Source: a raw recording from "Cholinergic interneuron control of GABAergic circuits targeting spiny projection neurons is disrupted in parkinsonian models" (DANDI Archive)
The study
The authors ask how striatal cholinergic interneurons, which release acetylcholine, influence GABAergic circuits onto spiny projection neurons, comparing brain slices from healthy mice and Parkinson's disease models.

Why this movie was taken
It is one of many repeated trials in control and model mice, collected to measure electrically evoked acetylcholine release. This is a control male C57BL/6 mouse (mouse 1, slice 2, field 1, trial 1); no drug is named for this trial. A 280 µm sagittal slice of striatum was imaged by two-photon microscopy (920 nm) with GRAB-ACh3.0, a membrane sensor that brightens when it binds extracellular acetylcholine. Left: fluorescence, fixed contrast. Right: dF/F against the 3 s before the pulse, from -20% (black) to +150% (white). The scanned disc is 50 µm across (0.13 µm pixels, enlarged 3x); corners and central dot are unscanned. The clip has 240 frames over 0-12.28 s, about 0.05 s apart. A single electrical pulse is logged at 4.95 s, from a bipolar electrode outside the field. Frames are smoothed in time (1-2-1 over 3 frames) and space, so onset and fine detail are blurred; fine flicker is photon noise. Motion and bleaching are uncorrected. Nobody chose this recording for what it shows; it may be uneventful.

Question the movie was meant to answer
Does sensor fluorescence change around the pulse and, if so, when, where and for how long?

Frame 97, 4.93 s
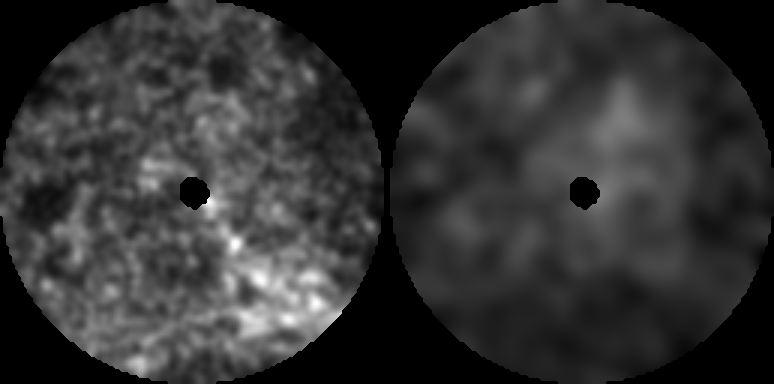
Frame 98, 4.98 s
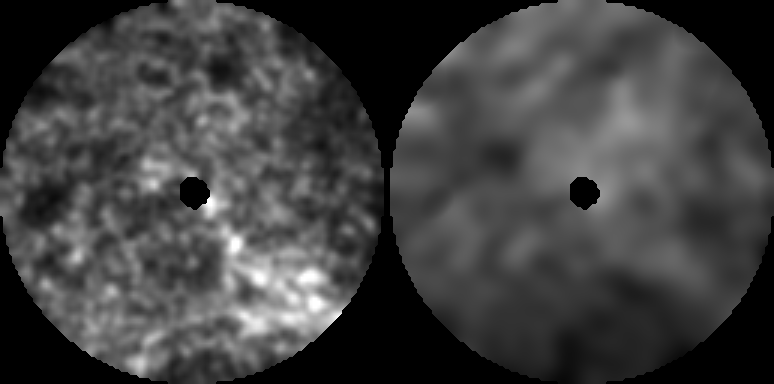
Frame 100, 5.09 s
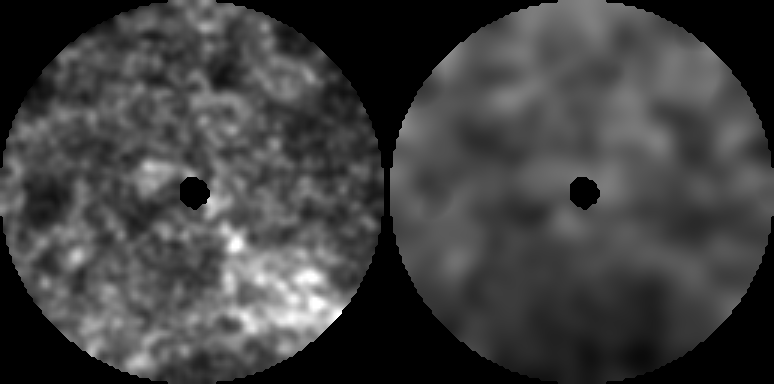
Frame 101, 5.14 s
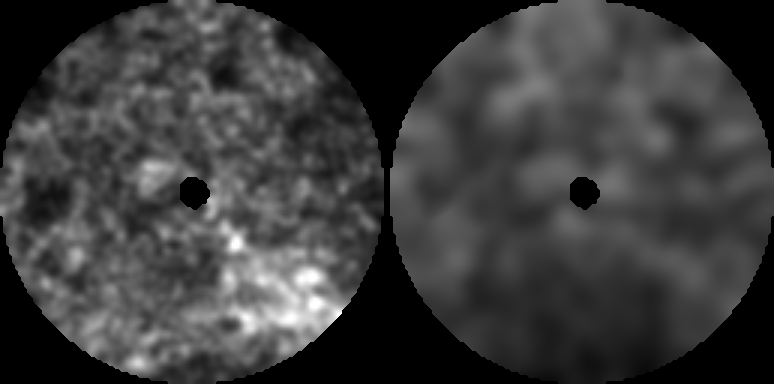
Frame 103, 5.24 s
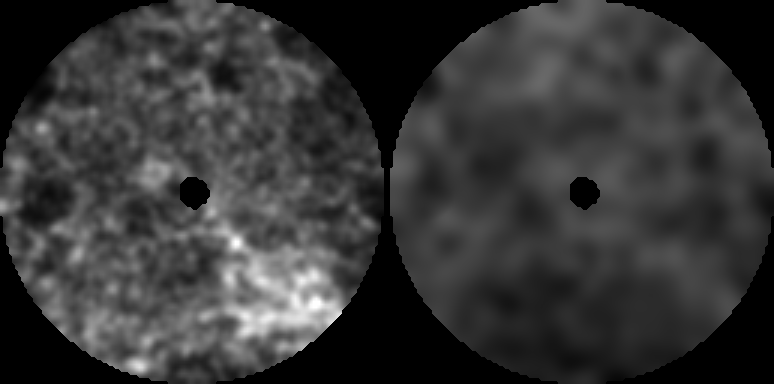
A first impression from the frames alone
Evoked acetylcholine signal is nearly absent in one sensor-rich part of the field. Seen: at 4.98, 5.09 and 5.14 s the upper, central and lateral neuropil is clearly raised, while a continuous lower crescent stays near baseline despite ample resting fluorescence. The inner bright sector responds, so brightness alone does not predict response size. The notes report no such one-sided loss in four other control fields. The weakness is one-sided, so centre-to-rim scan order does not explain it, and diffusion does not even it out over the next 0.3 s. Inference: fewer recruited cholinergic release sites, local acetylcholinesterase, a compartment border such as striosome/matrix or a fibre bundle, or fluorescence that cannot respond (internal sensor or autofluorescence). The last would lower dF/F without any acetylcholine difference. A lasting boundary within 50 µm would mean acetylcholine volume transmission can be sharply patterned.

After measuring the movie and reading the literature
Bright patch of striatum barely senses released acetylcholine
In one recording of one 50 µm field of mouse striatum, a patch glowing brightly with acetylcholine sensor barely responded to a stimulus that lit up the rest of the field, perhaps because it is a different kind of tissue or holds sensor that cannot respond.

First, what could not be tested. There is one trial of this field, and no saturating acetylcholine, stain or moved electrode. The weak response is seen; its cause is not known.

After a single electrical pulse, acetylcholine sensor brightens by 30-40% over most of this field. The lower rim does not follow. Bleach-corrected dF/F falls from 39% in the upper field to 29% just above the zone, then 17%, 11% and 1.5% at the bottom edge, where sham windows vary by about 1%. The difference is present in 10 of 10 frames from 4.93 to 5.39 s, and 0 of 13 sham windows give a false patch. The first reader was right about the pattern, except that the zone is graded and only its outermost strip is nearly silent.

Brightness does not explain it: at four matched levels of resting fluorescence the lower zone responds at 1-12% and the rest at 26-35%. Nor does processing. The clip is a single plane with temporal and spatial smoothing, which blurs edges but cannot remove a response from one side; measured drift would change the strips by less than 1%. A focus shift was not tested. The opposite rim responds normally.

If inert fluorescence merely lay on top of ordinary neuropil, the raw change would survive. It falls from 164 to 62 counts although resting fluorescence is nearly double. Responsive neuropil is therefore partly replaced, or receives less transmitter. I favour replacement: sensor-bearing axons, dendrites or cell bodies with few release sites nearby, or sensor held inside cells. The sensor is driven by a neuronal promoter, so this is plausible, but it is inference, and the texture test was inconclusive.

Several results count against a stronger claim. The edge is sharp in only 1 of 3 column bands (2.4 µm) and gradual or undetermined in the other two, so neither a continuous border nor some weakening with distance from the electrode is settled. The lower/upper ratio rises from 0.12 to 0.25 over 0.3 s, which late arrival or scan timing could give. Part of the bright sector responds well.

Of five other fields, 0 show a comparable one-sided rim loss, but 2 contain smaller bright, weakly responding patches beyond noise. Local weak patches may therefore be ordinary in these slices.

In the passages read, the source reports field-level traces and amplitudes, no maps. The nearest opened paper, PMC12711930, reports heterogeneous striatal acetylcholine microdomains in behaving mice. What remains is one evoked slice example of unknown cause, and a practical point: in this field the whole-field average, 26%, understates the upper part, 39%.

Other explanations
1. Less acetylcholine in otherwise normal neuropil (fewer recruited axons, more acetylcholinesterase, striosome edge). FOR: low raw dF; acetylcholine spread of about 1 µm allows sharp edges; striosomes can look darker for large cholinergic processes; the lower/upper ratio rises from 0.12 to 0.25 over 0.3 s, as late arrival from outside might give. AGAINST: that rise is confounded by scan position, since the radius-matched top rim shows a similar early lag; cholinergic neuropil is present in both compartments and crosses borders. Probability 0.2.
2. Electrode distance. FOR: a mild top-to-middle decline (42 to 28%), electrode about 150 µm away, and gradual decline in 2 of 3 column bands. AGAINST: no collapse in the other 5 fields; a 2.4 µm step in the right third. Probability 0.08.
3. Sensor already occupied at rest. FOR: bright and weak. AGAINST: equally bright pixels elsewhere respond at 26-33% and the dimmest lower pixels fail too. Probability 0.05.
4. Added autofluorescence or background alone. FOR: lowers dF/F. AGAINST: raw dF falls about 2.6-fold; bleaching is similar. Probability 0.03.
5. Motion, scan order, saturation, smoothing, noise. AGAINST: checks. In-plane drift only was measured; a focus shift was not tested. Probability 0.04.

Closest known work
Nearest: PMC12711930 (opened, passages). Two-photon imaging in behaving mice divides striatum into quadrats and finds heterogeneous acetylcholine microdomains. Same: the sensor signal differs between nearby places. Differs: in vivo and task-driven. Left as new: one electrically evoked example in a slice of weak response in sensor-bright tissue within 50 µm; its cause is untested.
PMC8878708 (opened, passages): review and model of striatal acetylcholine; cites a sensor-based length constant of about 1 µm. Makes sharp edges plausible; no such patch in the passages read.
PMC7850973 (opened, passages): spread length constant of about 0.75 µm for acetylcholine at single release sites. Scale only.
PMC5359318 (opened, passages): cholinergic neuropil is uneven, striosomes often darker for large cholinergic processes, but present in both compartments and crossing borders. Anatomy, not release.
PMC13320840 (opened, passages): the source; traces and amplitudes, no maps found.
Not opened: Graybiel 1986 on cholinergic neuropil and striosomal boundaries (cited in PMC8878708 and PMC5359318).

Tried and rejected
In-plane drift, bleaching, saturation, scan radius, noise and simple added background were each checked and do not explain the weakness.
Withdrawn on rechecking: a border a few micrometres wide along the whole zone. The step is sharp only in the right third.
Withdrawn: my doubt that the rec_16207823 patch was only noise. It exceeds 13 of 13 sham windows, which counts against this field being special.
Delayed spread into the zone: the y>=105 rise (0.29, 0.79, 1.01) is close to the radius-matched top rim (0.35, 0.90, 1.07) with SD 0.13, so no delay is established, though the lower/upper ratio does rise from 0.12 to 0.25.
Decay: y105-115 late/peak 0.33 +/- 0.09 against 0.44 (about 1.2 SD); slower near the bright border, 0.52 +/- 0.03. Not pursued.
The outermost rows read slightly negative (to -5.5%), within the 8x8-px block noise of about 5%.
A fibre texture test was inconclusive. Searches for fibre-bundle gaps in transmitter-sensor maps gave no match.

